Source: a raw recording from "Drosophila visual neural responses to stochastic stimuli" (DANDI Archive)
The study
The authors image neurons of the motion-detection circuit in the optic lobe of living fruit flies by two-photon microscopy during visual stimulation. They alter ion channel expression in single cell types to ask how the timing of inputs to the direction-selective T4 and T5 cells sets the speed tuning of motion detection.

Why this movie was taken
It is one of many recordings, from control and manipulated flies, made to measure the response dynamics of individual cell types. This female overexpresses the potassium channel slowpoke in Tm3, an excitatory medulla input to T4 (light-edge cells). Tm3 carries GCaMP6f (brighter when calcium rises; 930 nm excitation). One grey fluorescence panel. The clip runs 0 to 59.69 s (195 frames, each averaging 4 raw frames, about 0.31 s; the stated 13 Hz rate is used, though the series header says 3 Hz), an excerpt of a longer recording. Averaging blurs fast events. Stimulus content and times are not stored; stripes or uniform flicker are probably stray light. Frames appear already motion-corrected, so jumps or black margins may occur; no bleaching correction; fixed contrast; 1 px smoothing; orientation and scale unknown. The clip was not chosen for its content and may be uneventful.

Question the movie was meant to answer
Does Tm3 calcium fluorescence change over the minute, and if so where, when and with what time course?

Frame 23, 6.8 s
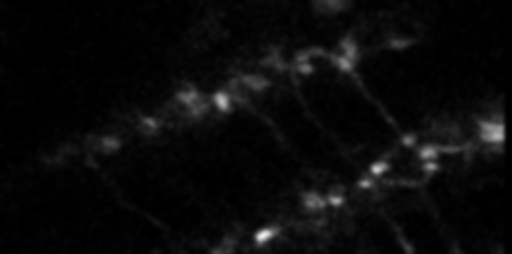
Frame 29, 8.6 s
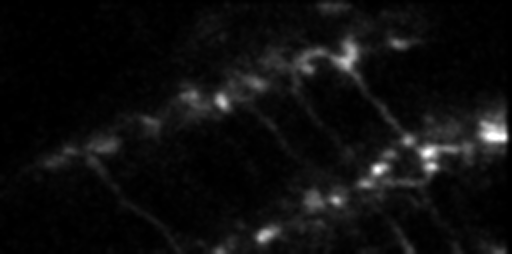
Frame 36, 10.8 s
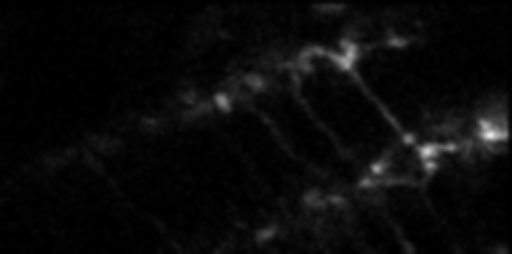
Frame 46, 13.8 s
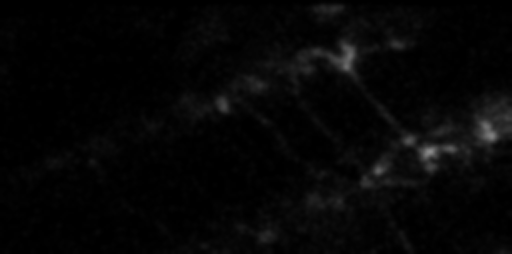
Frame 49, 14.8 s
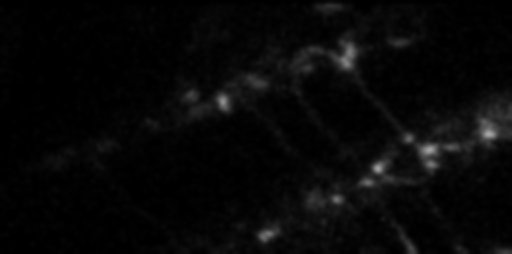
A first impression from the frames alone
Tm3 activity changes from irregular events to a regular cycle, and the early events do not fit the later phase. Seen (notes and sheets): rises near 32.0, 42.2 and 52.3 s and falls near 36.6, 46.8 and 56.9 s repeat about every 10.1 to 10.2 s. Arithmetic: extended backward, this rhythm predicts rises near 22, 12 and 1.5 s and falls near 26.5, 16.3 and 6 s. The 22.8 s rise and the drop after 16.9 s come close. The surges at 5.5-6.8 and 26.2-27.1 s, however, begin when calcium should be falling, and the 14.8 s jump comes in mid high phase. Inference: the excerpt may span two stimulus blocks, such as stochastic or moving input followed by timed flashes. Alternatively, other excitation may be added to a constant cycle. A nominal 10 s cycle measured as about 10.15 s would also put the true frame rate near 13.2 Hz, which is a usable clock check.

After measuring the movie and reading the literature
Fly visual neurons switch to a ten-second cycle
In one fly, calcium in motion-pathway neurons does not fit the later rhythm for about half a minute and then follows a steady ten-second on-off cycle that the five other flies checked also show at least in part, most simply because the visual display moved to another block, though no stimulus log is available to prove it.

Tm3 is a columnar light-ON input to T4, so its calcium should follow what the fly sees. What cannot be tested comes first: there is no stimulus log, the source paper was not open, and no other clip covers the same session time. The cause of the change is an inference from one fly.

The change itself is seen. Of 22 regions, 20 follow a 10 s, 5-s-on cycle after 31.5 s, and all 22 fail the same grid before 28 s; 20 of 22 meet both. Slow decay does not hide an early cycle: the left columns halve in 0.4-0.7 s, yet stay near floor in the first predicted on phase and reach 89% of maximum in the predicted off phase before 32 s. Averaging and smoothing cannot make such a shift; the excerpt does restrict the evidence to three late cycles. Motion in the image plane is small.

The late cycle is ordinary. All five other flies show it at about 10.0 s, four clearly and one strongly in only 7 of 25 regions, its left regions at opposite phase. It occurs in both controls and the knockdown, so overexpression is not required. In the four clear cases the phase of the late part also predicts the early part (r 0.85-0.91); here it gives 0.02. The best explanation is therefore a new stimulus block beginning around clip time 27-32 s, about 85%.

Several measurements limit this. I had taken a common phase across recordings as evidence for an external clock. Four equal-length recordings align (p = 0.005), but that uses a region I chose in one fly; without it p = 0.058, and all six together give 0.24. I withdraw it. The 113.2 s extra length of these files resembles the onset time but misses by about 1 s. The early part is not random either: a 9-10 s rhythm at another phase fits it moderately, and one predicted early on phase, at 21.8 s, does contain a rise. 'Irregular' should read 'not on the later grid'. The clock check at 13.2 Hz is unsupported.

Extra early excitation on a constant cycle (7%) or slow locking of Tm3 (5%) remain possible. The nearest paper opened, PMC11450186, uses separate noise, grating and 5 s ON/OFF flash blocks in related cells. What is left as new is a probable schedule boundary in one recording, helpful for reusing the data but of little biological novelty.

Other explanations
1. One constant 10 s stimulus, with extra excitation added early (arousal, movement, spontaneous): about 7%. For: surges could add; the 21.8 s on phase does show a rise. Against: no left-column rise in the expected on phase at 1.6-6.6 s (0.11 against 0.09 before it), and less signal at 11.7-16.7 s than before it. Behaviour was not recorded, so this is untested directly.
2. Slow entrainment or gain change in Tm3 under an unchanged stimulus: about 5%. For: amplitude and baseline change; the other clips all start later, so none tests an early unlocked state. Against: large early responses; four other flies hold phase throughout their clips.
3. Focus or motion artefact: about 1%. Against: shifts ≤3 px, no large jump at the events, fine structure kept. Motion in depth cannot be measured in one plane.
4. Stray stimulus light: about 1%. For: background correlates with signal (r = 0.84). Against: it spans only 10.6-40.7 units against hundreds, and the brightening follows neurites.
5. Rhythm caused by slowpoke overexpression: about 1%. Against: present in 2 of 2 controls and 1 of 1 knockdown.
6. Processing: frame averaging, smoothing and fixed contrast cannot create a 10 s cycle or a shift in its phase. Excerpting does matter: it limits the evidence to three late cycles and one transition. A splice or dropped frames in the raw file cannot be excluded; no duplicate frames were found.

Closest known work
- PMC11450186 (opened, Methods passages), the nearest paper opened: medulla and T4/T5 imaging with separate stimulus blocks, including 5 s ON and 5 s OFF full-field flashes, 4 s gratings alternating with 4 s mean luminance, and white noise. Same: timed stimulus-rest schedules and a 10 s flash cycle. Differs: different laboratory, mainly Tm1/Tm9, no slowpoke. Left as new: only the blind recovery of a likely schedule change in this one recording.
- PMC13211874 (opened, passages): Mi1 and T4/T5 responses to ternary noise and full-field flashes. Differs: C2/C3 silencing, no Tm3 slowpoke.
- PMC9474608 (source): could not be opened.
- PMC8371135: abstract only, not opened; other cells.

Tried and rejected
- Shared phase across animals as proof of an external clock: withdrawn. p = 0.005 (4 recordings) depends on a region chosen in rec_15983209; 0.058 without it, 0.24 for all six ungrouped.
- 13.2 Hz clock check: not supported.
- Staggered onsets as proof of early moving stimuli: unspecific.
- rec_15983209 as a non-cycling counterexample: averaged trace aperiodic (late-part r 0.28), but 7 of 25 ROIs exceed R2 0.3; 17 of 25 beat spectral surrogates at p < 0.05, mostly with weak effects and two opposing phases.
- Recording-length excess of 113.2 s: lead only, about 1 s misfit.
- Slow decay masking an early cycle: rejected in fast left columns.

